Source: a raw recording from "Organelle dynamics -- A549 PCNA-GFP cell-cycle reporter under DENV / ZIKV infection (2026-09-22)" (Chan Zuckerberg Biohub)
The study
Live human lung adenocarcinoma A549 cells, endogenously tagged with PCNA-GFP, were left uninfected (well C2) or infected with dengue virus (C3) or Zika virus (C4), both at MOI 5, with 70,000 cells seeded per well. They were imaged in 3D on a correlative label-free and light-sheet microscope, 28 fields per condition.

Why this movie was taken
It is one of the Zika fields in a collection following cell-cycle state and cell appearance during infection; it was not chosen for what it shows. Left: PCNA fluorescence (white), a reporter of S-phase DNA replication foci. Right: label-free phase of the same field, one plane. There are 91 frames, 30 min apart, from 3 to 48 h after infection, at 0.227 µm per pixel. No channel reports which cells are infected. The fluorescence is a projection that may not span the cells' whole depth, shown at gamma 0.55 with fixed contrast; the brightest parts can saturate. Bleaching, drift and focus are uncorrected. Fields of one well can overlap, so they are not independent replicates.

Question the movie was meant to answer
In a Zika-exposed culture, how do the PCNA pattern and brightness, cell division, and cell shape and survival behave over time, and does this differ from uninfected or dengue-exposed cells?

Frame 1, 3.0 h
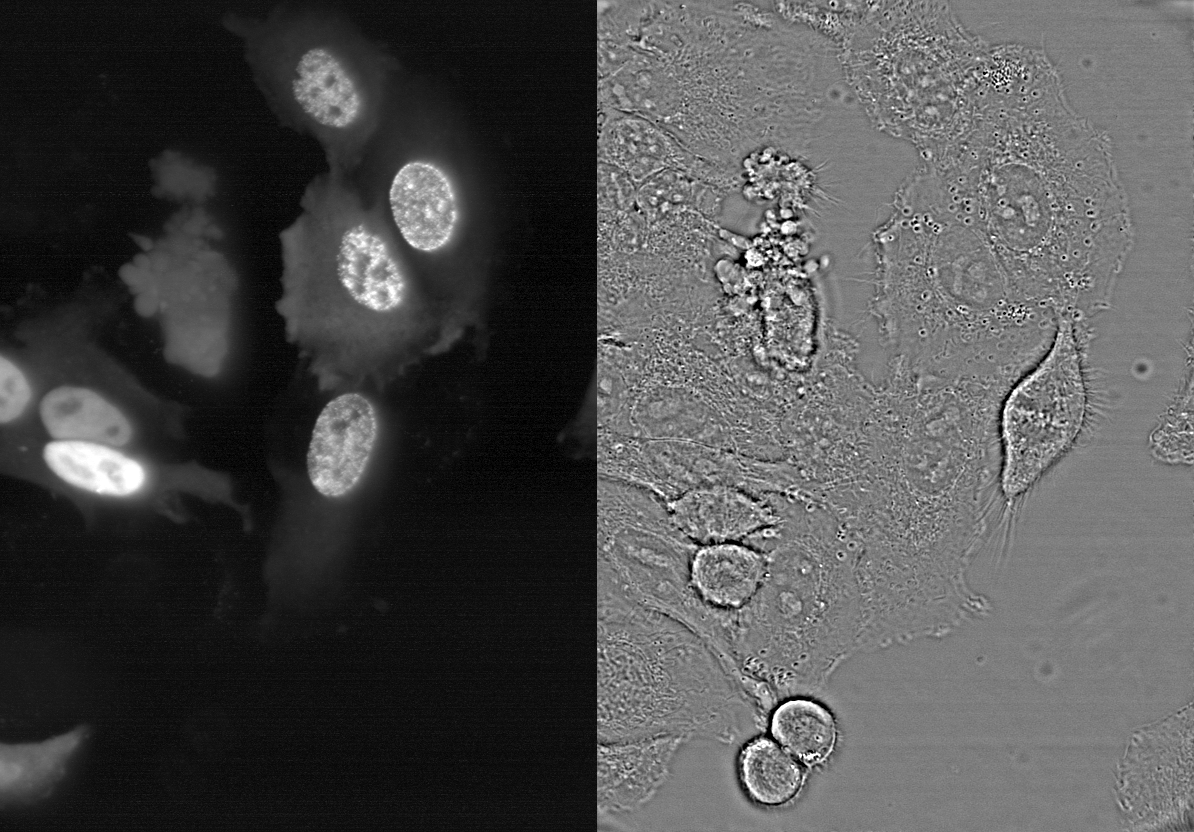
A549 cells grow as a spread epithelial sheet, and here some of them report their cell-cycle state through tagged PCNA, the sliding clamp that holds DNA polymerase on its template. PCNA is diffuse in the nucleus in G1 and G2 and gathers into replication foci in S phase, typically many small ones early and fewer, coarser ones late. Zika, an RNA virus, copies its genome on ER membranes in the cytoplasm and does not need host S phase. The experiment asks whether the infected culture nonetheless changes its replication, division or survival.

At 3 h the cells are out of step. Four nuclei are replicating: three carry fine speckles, while the fourth has brighter clusters around dark nucleoli, which one frame cannot stage. Three neighbours hold smooth PCNA with dark nucleoli, so they are in G1 or G2, which a single frame cannot separate. Many spread cells and several rounded ones, including a touching pair that may be recent daughters, show no clear PCNA signal. A spindle-shaped one has a bar across its middle, possibly a chromosome plate.

One cell is blebbing heavily, its PCNA spread without a nuclear boundary. Death or a turbulent exit from mitosis could look like this. New Zika is normally not released for many hours after entry, so I would not blame the virus.

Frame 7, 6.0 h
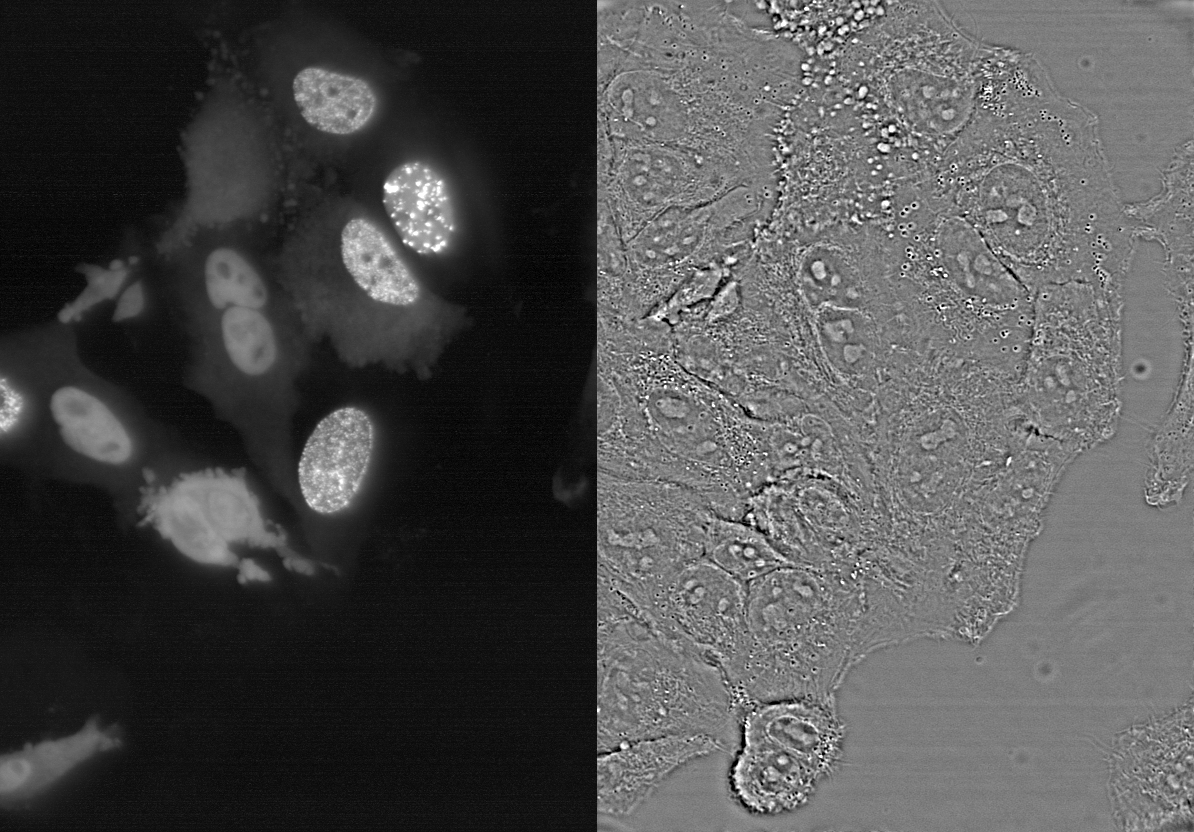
The culture is still cycling, and the heavily blebbing cell was leaving mitosis: its blebs subside and it spreads with two smooth, touching, nucleolated nuclei, re-formed by about 4 h. Both nuclei seem to share one body, while a connected PCNA-filled piece with no visible nucleus draws away, so cytokinesis was probably misplaced or failed. The spindle-shaped cell also divides, giving two blebbing daughters by 3.5 h that flatten within an hour.

The brightest neighbour was in G2. It rounds up at 4.5 h and PCNA floods the whole cell as the nuclear envelope breaks down, then it furrows and blebs by 5 h. By 6 h two faint nuclear outlines are returning, but separation into two daughters is not yet clear.

Replication also advances. The outermost nucleus turns from fine speckles to large, sparse foci, as in late S. A nucleus cut by the field edge, smooth before, shows foci from 5.5 h, so it has just left G1. The nucleus with bright clusters around its nucleoli now looks finer and more even, so those clusters were probably an early-S pattern. Nothing here points to a Zika effect.

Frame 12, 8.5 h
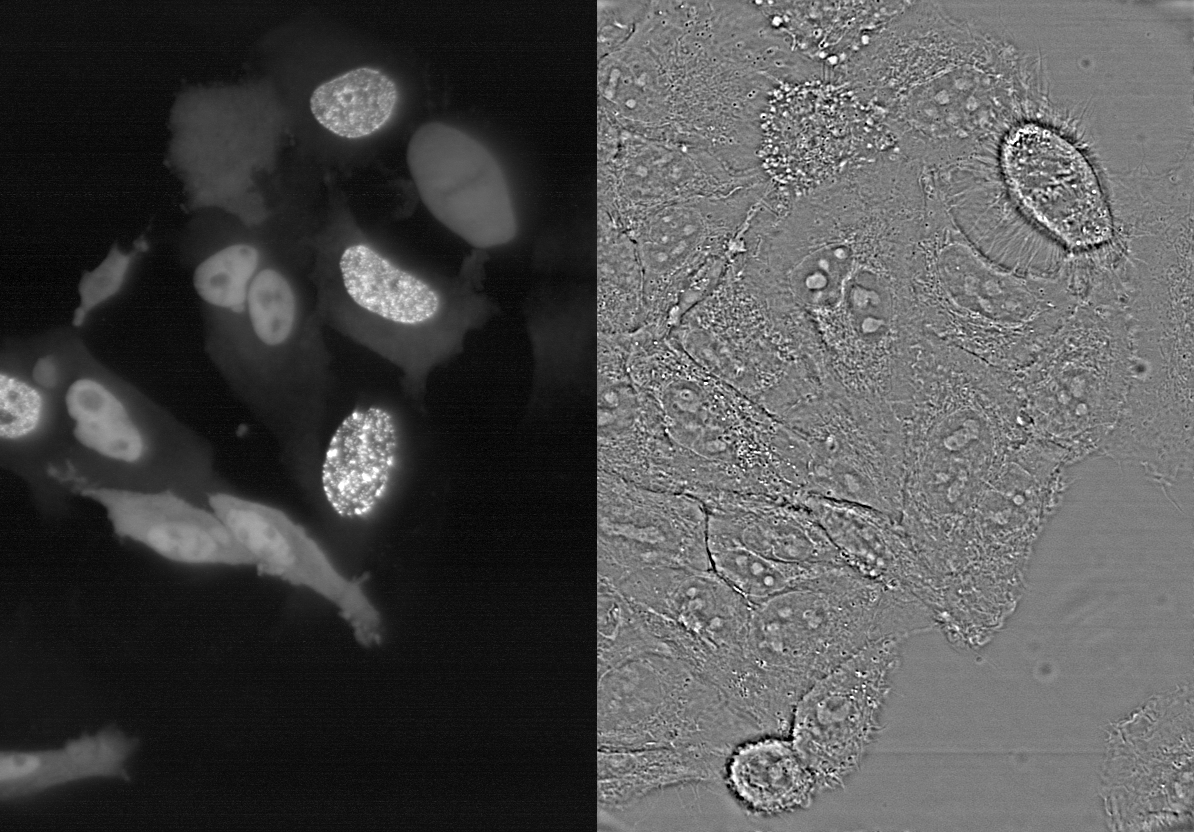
The outermost cell completes S phase and goes straight on to mitosis, so nothing is holding it in G2. Its large late-S foci shrink to a few specks by 6.5 h and its PCNA is smooth by 7 h, as clamps are unloaded. Between 8 and 8.5 h it rounds up on retraction fibres and PCNA fills the whole cell. A dark band across its middle is probably the metaphase plate, since condensed chromosomes exclude PCNA. G2 lasted only about 1.5–2 h.

The earlier dividing cell does complete division: two flattened daughters share a clear border by 7.5 h, and their nuclei are regaining PCNA. In the binucleate cell, both nuclei stay together while the piece without a nucleus remains separate and changes shape, supporting failed or misplaced cytokinesis.

The lower replicating nucleus coarsens toward late S, while two neighbours keep finer foci. One member of the rounded pair spreads; the other stays round. Cycling continues, with no evident Zika effect.

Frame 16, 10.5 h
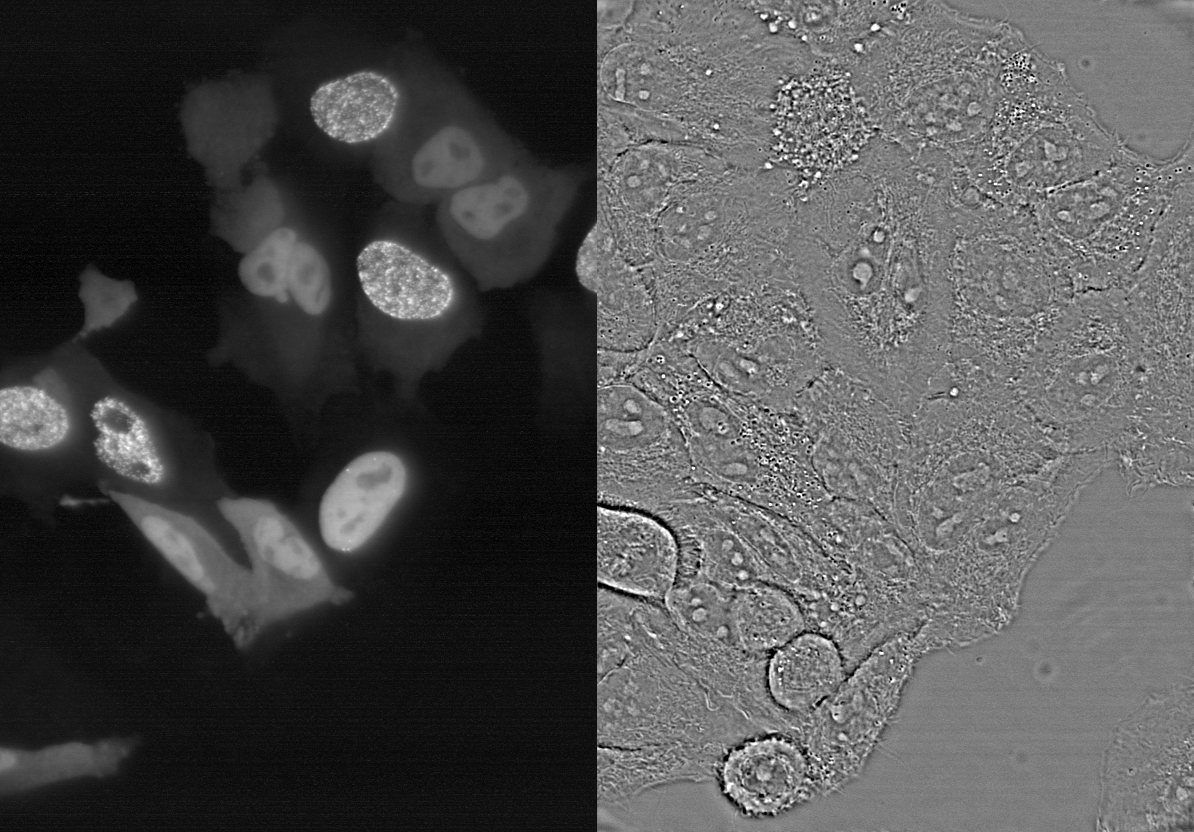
The cycle is moving through its gates unhindered. The metaphase cell divides within 30 minutes: by 9 h two daughters are already spreading, and by 9.5 h they have rebuilt nuclei that re-import PCNA, which now outline nucleoli.

Two neighbours cross S-phase boundaries in opposite directions. The smooth, nucleolated nucleus beside the edge cell shows only a few specks at 9.5 h, then fills with foci by 10 h, so it was in G1 and its origins fired quickly, probably in a near-synchronous burst. The lower nucleus does the reverse: its coarse foci thin to scattered large ones at 10 h and are nearly gone by 10.5 h, as the last late-replicating DNA finishes and clamps unload into G2. Three others keep fine foci.

Among cells without readable PCNA, one rounds by 10 h and appears to have divided by 10.5 h, while another rounds at the edge. The persistently round cell has stayed round for over 7 h, too long for ordinary mitosis; arrest or poor attachment is possible. Zika is not visibly blocking the cycle.

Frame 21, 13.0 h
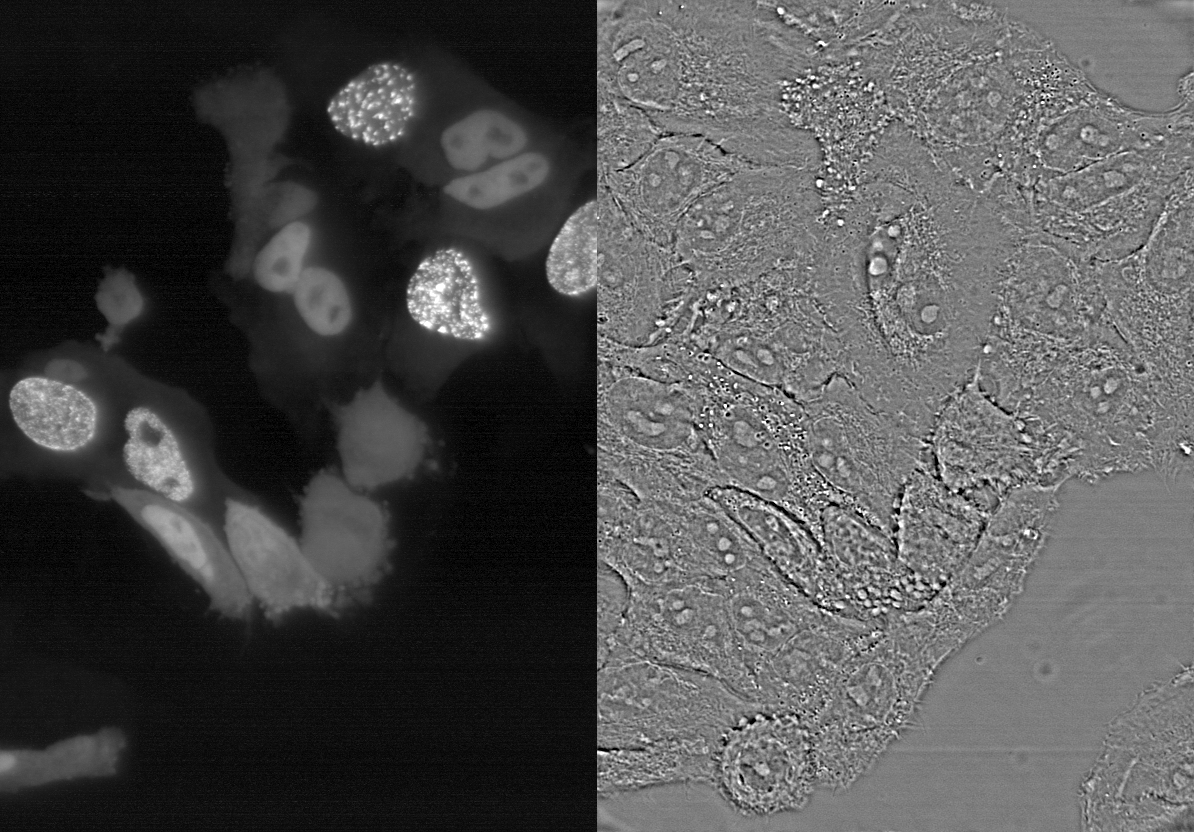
The lower cell closes the loop from replication to division. Its last few PCNA foci linger at the nuclear rim at 11 h and are gone by 11.5 h. By 12 h its nucleolar gaps fade, as expected when nucleoli disassemble in prophase, and by 12.5 h the envelope has opened, so PCNA fills the whole cell and dims by dilution. By 13 h two blebbing daughters have separated. G2 lasted only about 1–1.5 h, again arguing against a checkpoint block.

Two upper replicating nuclei coarsen from fine foci to large bright clusters, moving toward late S; two on the opposite side keep finer patterns. Both the smooth pair born near 9 h and the binucleate cell remain in G1-like states.

One daughter of the cell that divided near 5 h is changing: its nuclear outline blurs into the cytoplasm as it contracts and gathers refractile vesicles. Crowding or thickening could explain this; early damage is possible. The long-rounded cell persists and seems to hold nucleolus-like bodies, making poor attachment likelier than mitotic arrest.

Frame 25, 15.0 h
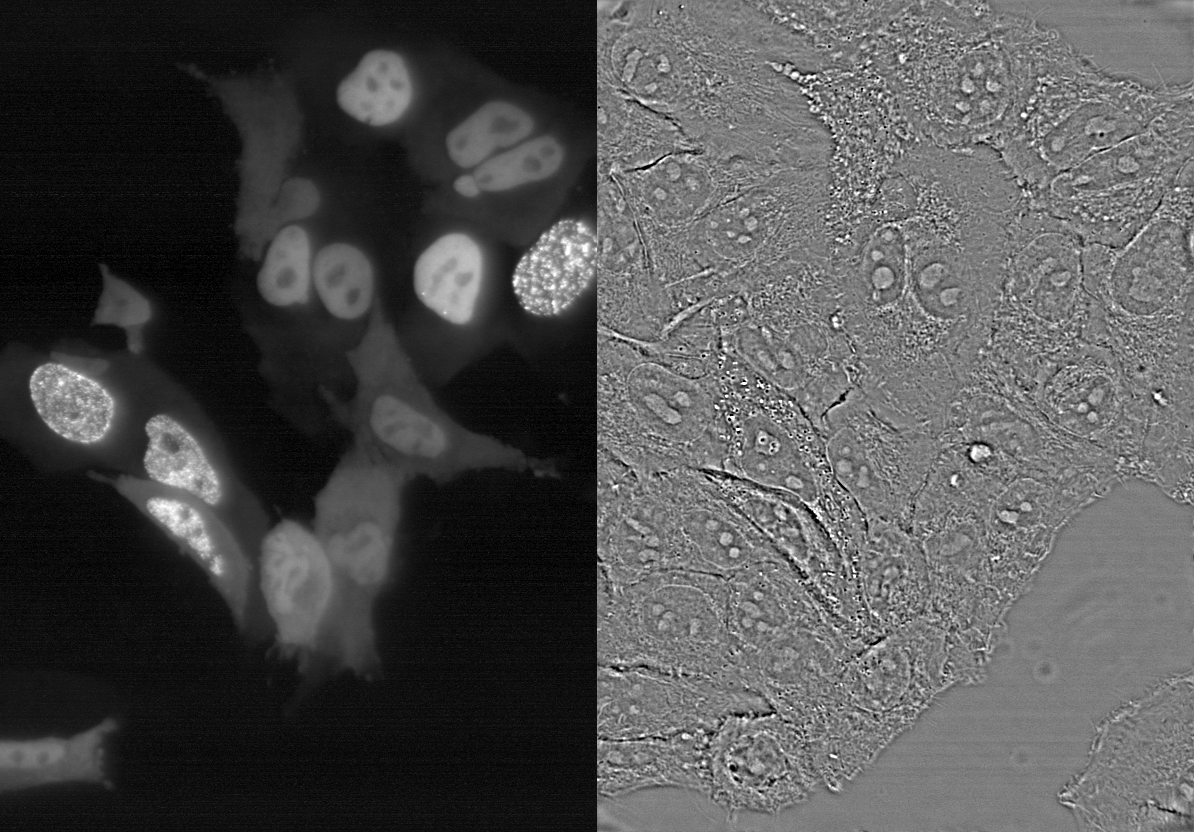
The sheet now empties two cells out of S phase and starts another. In the uppermost nucleus, large foci give way to smooth PCNA by 13.5 h. Its lower neighbour gathers PCNA into its largest, sparsest foci at 14 h, then keeps only a few rim specks by 14.5 h. The clamps are probably unloading as the last late-replicating DNA finishes, taking both into G2. Both were already replicating at 3 h, so their S phases lasted at least 10.5 and 11.5 h.

One daughter born near 5 h passes from smooth PCNA to bright foci between 13 and 13.5 h, so its G1 lasted about 8 h. Its sister, which I suspected of early damage, respreads and regains a clear, unspeckled nucleus; temporary contraction or crowding now fits better.

The newest daughters flatten rapidly and re-import PCNA, with faint nuclei at 13.5 h sharpening by 15 h. The edge nucleus coarsens its foci, while two opposite remain in S. One nucleus of the pair born near 9 h buds a small lobe, cause unknown. Nothing yet suggests Zika blocks G1/S or mitotic exit.

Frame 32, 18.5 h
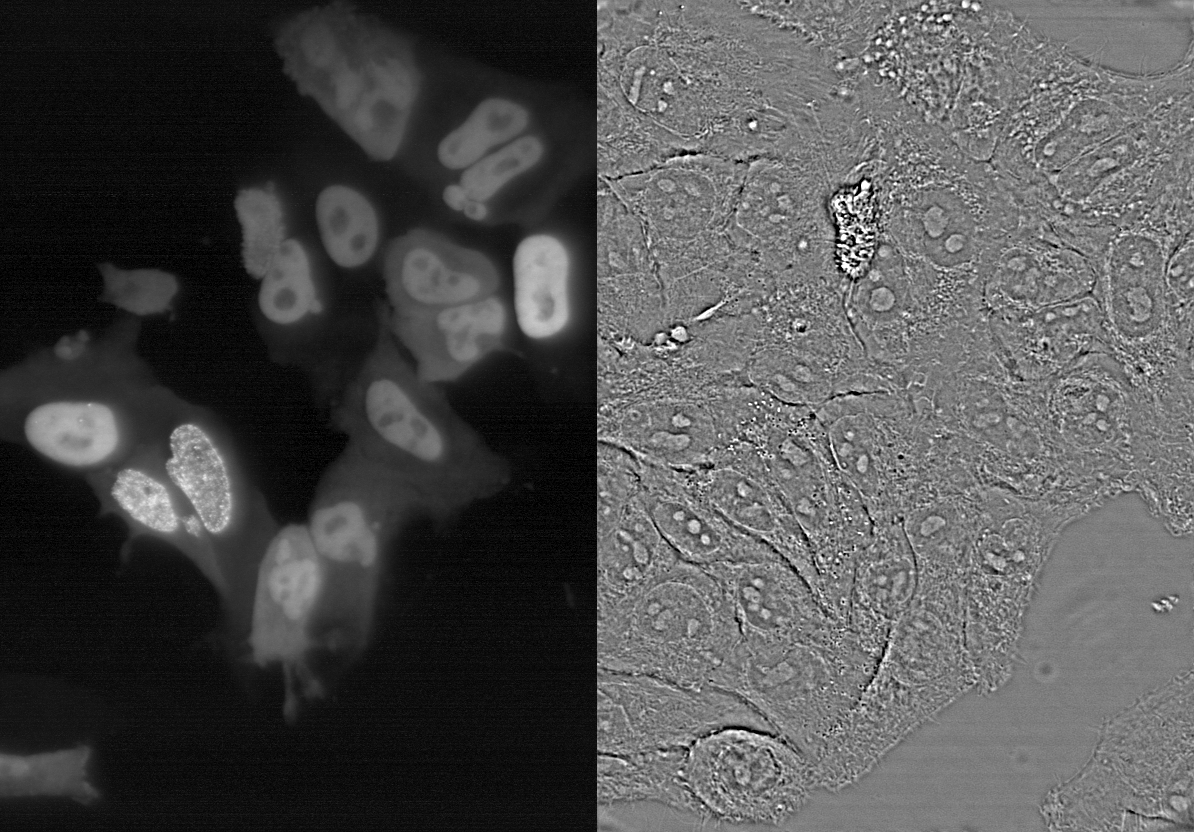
Both cells that had just entered G2 now divide, and two more replace them there. The uppermost cell rounds and floods with PCNA by 15.5 h, about 2 h after losing its foci. It splits by 16.5 h, and a clear border separates two daughters at 17 h, but several uneven nuclear masses return instead of two tidy nuclei, so segregation or nuclear reassembly probably went wrong. Its lower neighbour divides between 16 and 17 h, and both daughters re-import PCNA by 17.5 h into lobed nuclei.

The edge nucleus falls from many large foci at 16 h to almost none at 17.5 h; it entered the field already replicating, so the length of its S phase is unknown. The outermost nucleus opposite coarsens until 17.5 h, then clears by 18.5 h. Its foci began near 5.5 h, giving an S phase of about 13 h. Two beside it keep replicating, one next to a small PCNA-positive nuclear fragment.

The binucleate cell's nucleus-free fragment abruptly shrivels at 18.5 h. Unable to make new mRNA, it may be failing without any help from Zika. The paired nuclei's lobe is now two buds, possibly from a weakened envelope.

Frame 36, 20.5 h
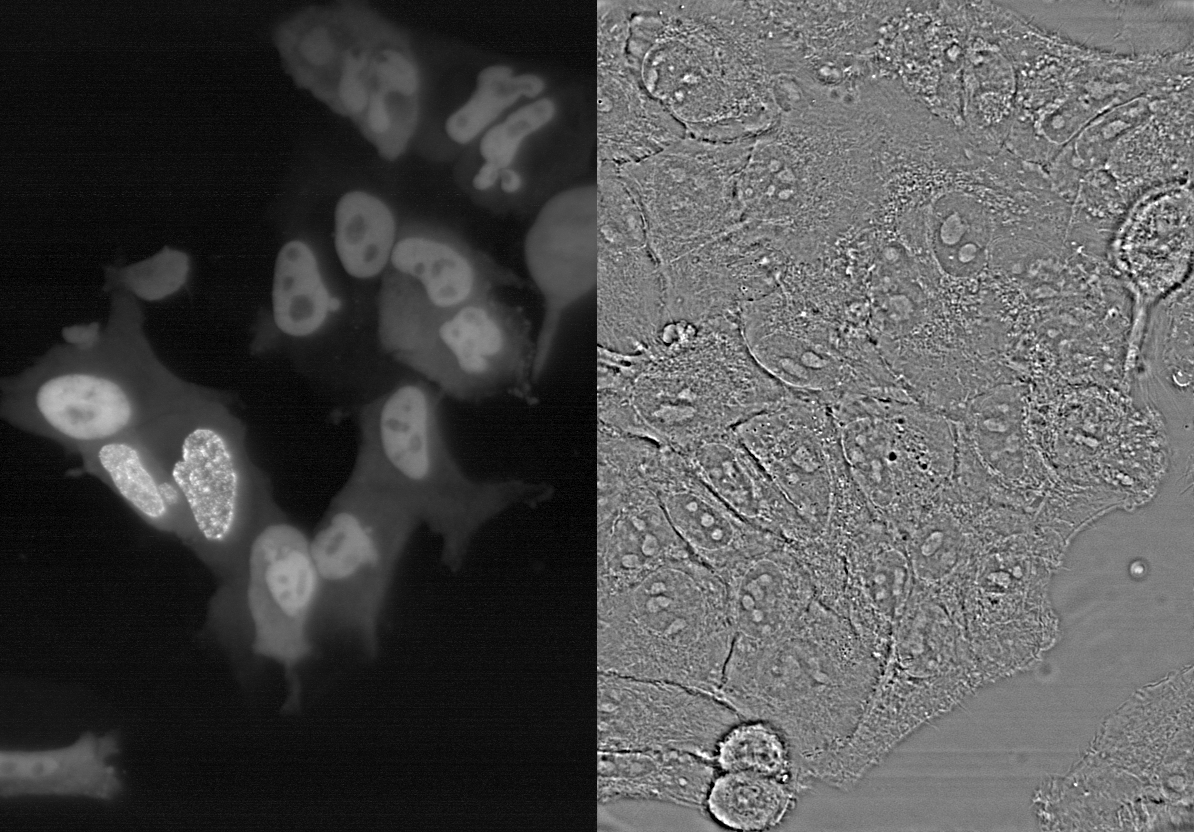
The edge cell completes its G2 and enters mitosis. Its PCNA stays bright and smooth through 19.5 h, then spreads through the whole cell by 20 h as the nuclear envelope opens. By 20.5 h the cell is a ball on a tapering retraction process, roughly 2.5–3 h after its last large foci. The outermost nucleus opposite is still in G2, while its two S-phase neighbours coarsen their foci.

The long-rounded cell, without readable PCNA, had partly flattened and shown an interphase nucleus. It now rounds tightly at 20 h and splits by 20.5 h, so its long rounding was not mitotic arrest and it could still divide.

The nucleus-free fragment dies: after shrivelling it swells into a fading balloon at 19.5 h and loses its PCNA by 20 h, probably because its membrane ruptured. Its former partner's nuclei survive.

The paired nuclei become more deeply indented and budded. Flavivirus-remodelled ER can indent nuclei in other infected cells, but crowding, cytoskeletal tension or a weak lamina fit equally well here.

